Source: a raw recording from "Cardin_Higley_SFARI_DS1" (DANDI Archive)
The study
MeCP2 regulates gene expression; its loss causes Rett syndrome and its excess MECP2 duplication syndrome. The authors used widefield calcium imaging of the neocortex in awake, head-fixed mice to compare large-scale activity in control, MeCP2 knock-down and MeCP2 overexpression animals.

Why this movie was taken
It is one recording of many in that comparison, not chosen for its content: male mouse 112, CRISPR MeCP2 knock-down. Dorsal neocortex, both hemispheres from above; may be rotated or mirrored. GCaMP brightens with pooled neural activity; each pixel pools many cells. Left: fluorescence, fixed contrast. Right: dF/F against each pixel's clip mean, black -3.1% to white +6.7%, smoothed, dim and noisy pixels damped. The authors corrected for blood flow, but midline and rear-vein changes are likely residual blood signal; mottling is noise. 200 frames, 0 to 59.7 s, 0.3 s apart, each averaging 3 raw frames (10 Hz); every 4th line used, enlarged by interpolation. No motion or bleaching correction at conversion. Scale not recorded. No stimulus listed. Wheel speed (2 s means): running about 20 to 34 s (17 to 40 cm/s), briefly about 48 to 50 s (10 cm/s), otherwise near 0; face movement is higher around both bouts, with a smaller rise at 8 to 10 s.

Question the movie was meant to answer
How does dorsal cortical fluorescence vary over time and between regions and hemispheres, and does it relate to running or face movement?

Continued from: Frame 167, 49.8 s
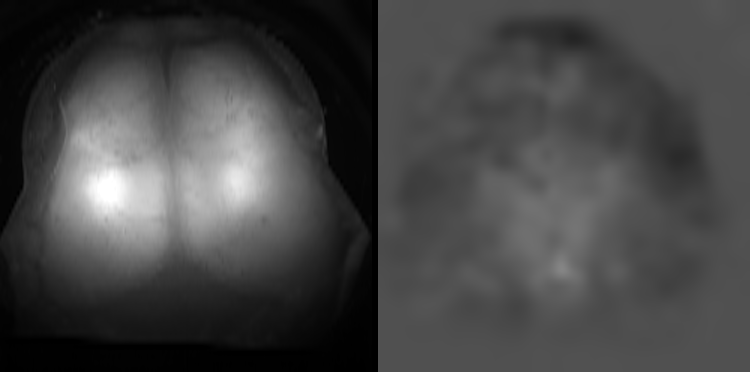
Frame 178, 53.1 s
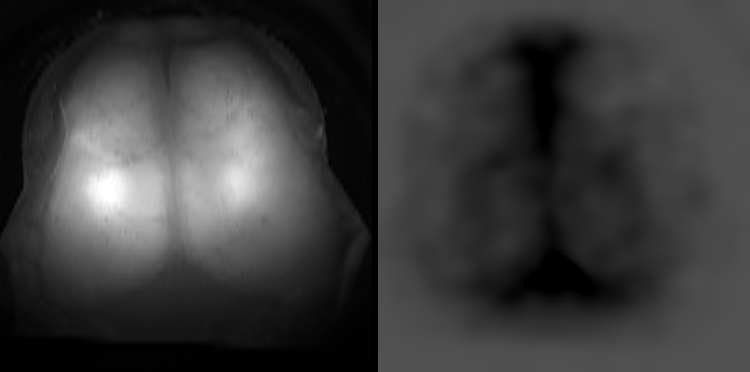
The cortex winds down after the second bout in an uneven series of falls and rebounds, ending in another two-sided low state. It first drops to about -0.9% at 50.1 s, with lateral and frontolateral cortex lowest, near -1 to -1.5%. Medial posterior cortex then regains about 1% at 50.4 s, and the mid-hemisphere patches rise to about 0.5% on both sides at 50.7 s, as the wheel averages its last 1 cm/s. Some somatosensory activity may therefore outlast this bout after all, perhaps with final small steps.

Most regions are below their mean by 51.3 s, recover to about their mean by 52.2 s with frontolateral cortex about 0.6% above it on both sides, and reach roughly -1 to -1.5% by 53.1 s, with deeper paired mid-hemisphere dips. Arousal and stepping feedback have probably withdrawn, as after the first run, but less steadily.

The rear sinus flickers, dark at 51.3 s, near its mean at 51.6 s and saturated dark at 51.9 s, while cortex changes much less; then the frontal midline darkens progressively. The flicker suggests local vessel movement or blood pulsation, whereas the later spread and persistence fit blood volume, which may deepen the final cortical fall.

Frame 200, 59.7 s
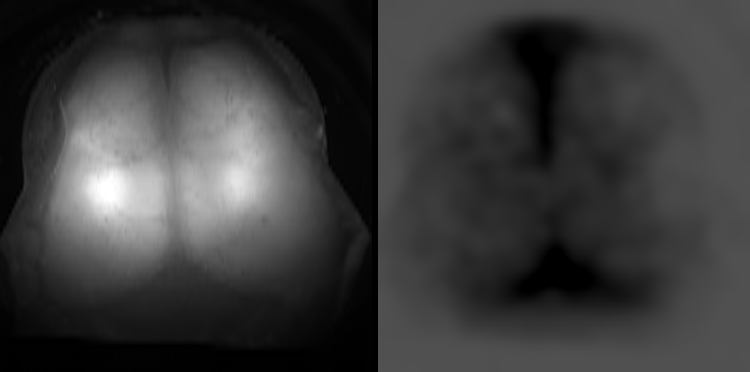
The cortex ends the recording in fluctuating quiet wake, without settling into the low state. While the mouse sits still, both hemispheres partly recover at 54.0 s and sink to roughly -1.2 to -1.4% at 55.2 to 55.5 s. At 56.7 to 57.0 s mid-hemisphere and posterior cortex rises briefly to about 0.5% above its mean on both sides, while frontal cortex beside the midline stays more than 1% below. The cortex falls again by 57.3 s, varies between about -0.6 and -0.9%, and reaches -1.2% at 59.7 s. Shared thalamic and callosal drive, biased by slow arousal shifts, probably waxes and wanes as it did before the first run.

The rear sinus stays dark, widest with the cortical dips at 55.5 and 57.3 s, so blood probably shapes part of this rhythm. During the rise at 56.7 to 57.0 s, however, the sinus is saturated dark while nearby posterior cortex is above its mean, so the two are not locked together and that rise is more likely neuronal. From 58.8 to 59.4 s the mid-hemisphere dip is slightly deeper in one hemisphere, perhaps through unequal somatosensory drive or a local vessel, but both sides match by 59.7 s.

Across the clip, the largest two-sided cortical surges accompany running onsets, with a smaller burst near the minor rise in face movement; one animal cannot link this pattern to MeCP2 loss.

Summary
The cortex behaves as a coupled two-hemisphere network whose pooled calcium signal follows behavioural state, probably through arousal neuromodulators, thalamic input and callosal connections. In quiet wake it drifts about 0.5 to 1.5% below its mean with short returns to it, as at 12.9 and 15.3 s. A bilateral burst at 7.8 to 8.4 s, near a trace of wheel movement and the small rise in face movement, is followed at 9.0 s by a one-sided event. A brief rise at 18.9 to 19.2 s precedes the first strong running response, which builds from 20.1 s and peaks near 5% at 21.0 s. The cortex dips at 24.6 s, reactivates at 25.5 and 28.8 s, and withdraws by 33.9 s. A low state of about -2% follows and recovers about halfway by 42.9 s. The second bout repeats a surge, from 47.1 s to a peak at 48.9 s, then falls with rebounds. Paired mid-hemisphere patches, probably limb somatosensory cortex, are often strongest during running and lowest afterwards. Midline and rear sinus changes, bright during running and mostly dark at rest, are probably vascular: locomotion lowers haemoglobin in large midline and meningeal veins in other work (PMC11931294). They contaminate some cortical steps. The image shows no measurable sideways shift, so lateral brain movement explains little.

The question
The movie answers the question partly. Cortical fluorescence varies mainly as a shared, bilateral signal, with the two mid-hemisphere patches almost perfectly correlated. Regional differences are smaller: mid-hemisphere patches persist at 33.9 s and lead at 48.0 s, while frontolateral cortex is often least active. Hemispheric differences are brief, as at 9.0, 34.2 and 48.0 s. Over 2 s averages the cortex follows both wheel speed (r about 0.75) and face movement (about 0.85). Within the still periods it also follows face movement (0.68, or 0.53 without the 8 to 10 s burst), so the face relation is not only running, though it is modest. During the long run cortical signal falls as speed rises, so starting to run matters more than speed. A control mouse shows running surges, paired patches and a running-bright sinus too, so none of these is specific to MeCP2 loss. Averaged wheel speed and blood limit timing and size.

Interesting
1. The cortex rises at 18.9 and 47.1 s, close to each running bout, which could reflect arousal or motor preparation. Confidence is low: the wheel averages zero around the first, but already 2 cm/s around the second. Align many onsets to unsmoothed wheel, pupil and paw video.

2. Sustained running produces a surge, a trough at 24.6 s and reactivation at 25.5 s, suggesting that onset drive and ongoing effort are separate inputs. A control mouse shows a similar trough and second peak within one bout. I am confident of the sequence, but not of its neuronal cause. Compare it with calcium-independent reflectance and running speed, then record from neurons or block noradrenergic and cholinergic receptors.

3. Mid-hemisphere patches reverse from about 1% up at 33.9 s to about -2% by 35.1 s, with one hemisphere leading by about half a second. Lost stepping feedback or lingering inhibition could cause this. Confidence is moderate for the reversal and low for the mechanism, since the sinus changes at the stop too and running raises the clip mean. Map limb cortex by paw stimulation, measure blood volume separately, and image inhibitory neurons across stops.

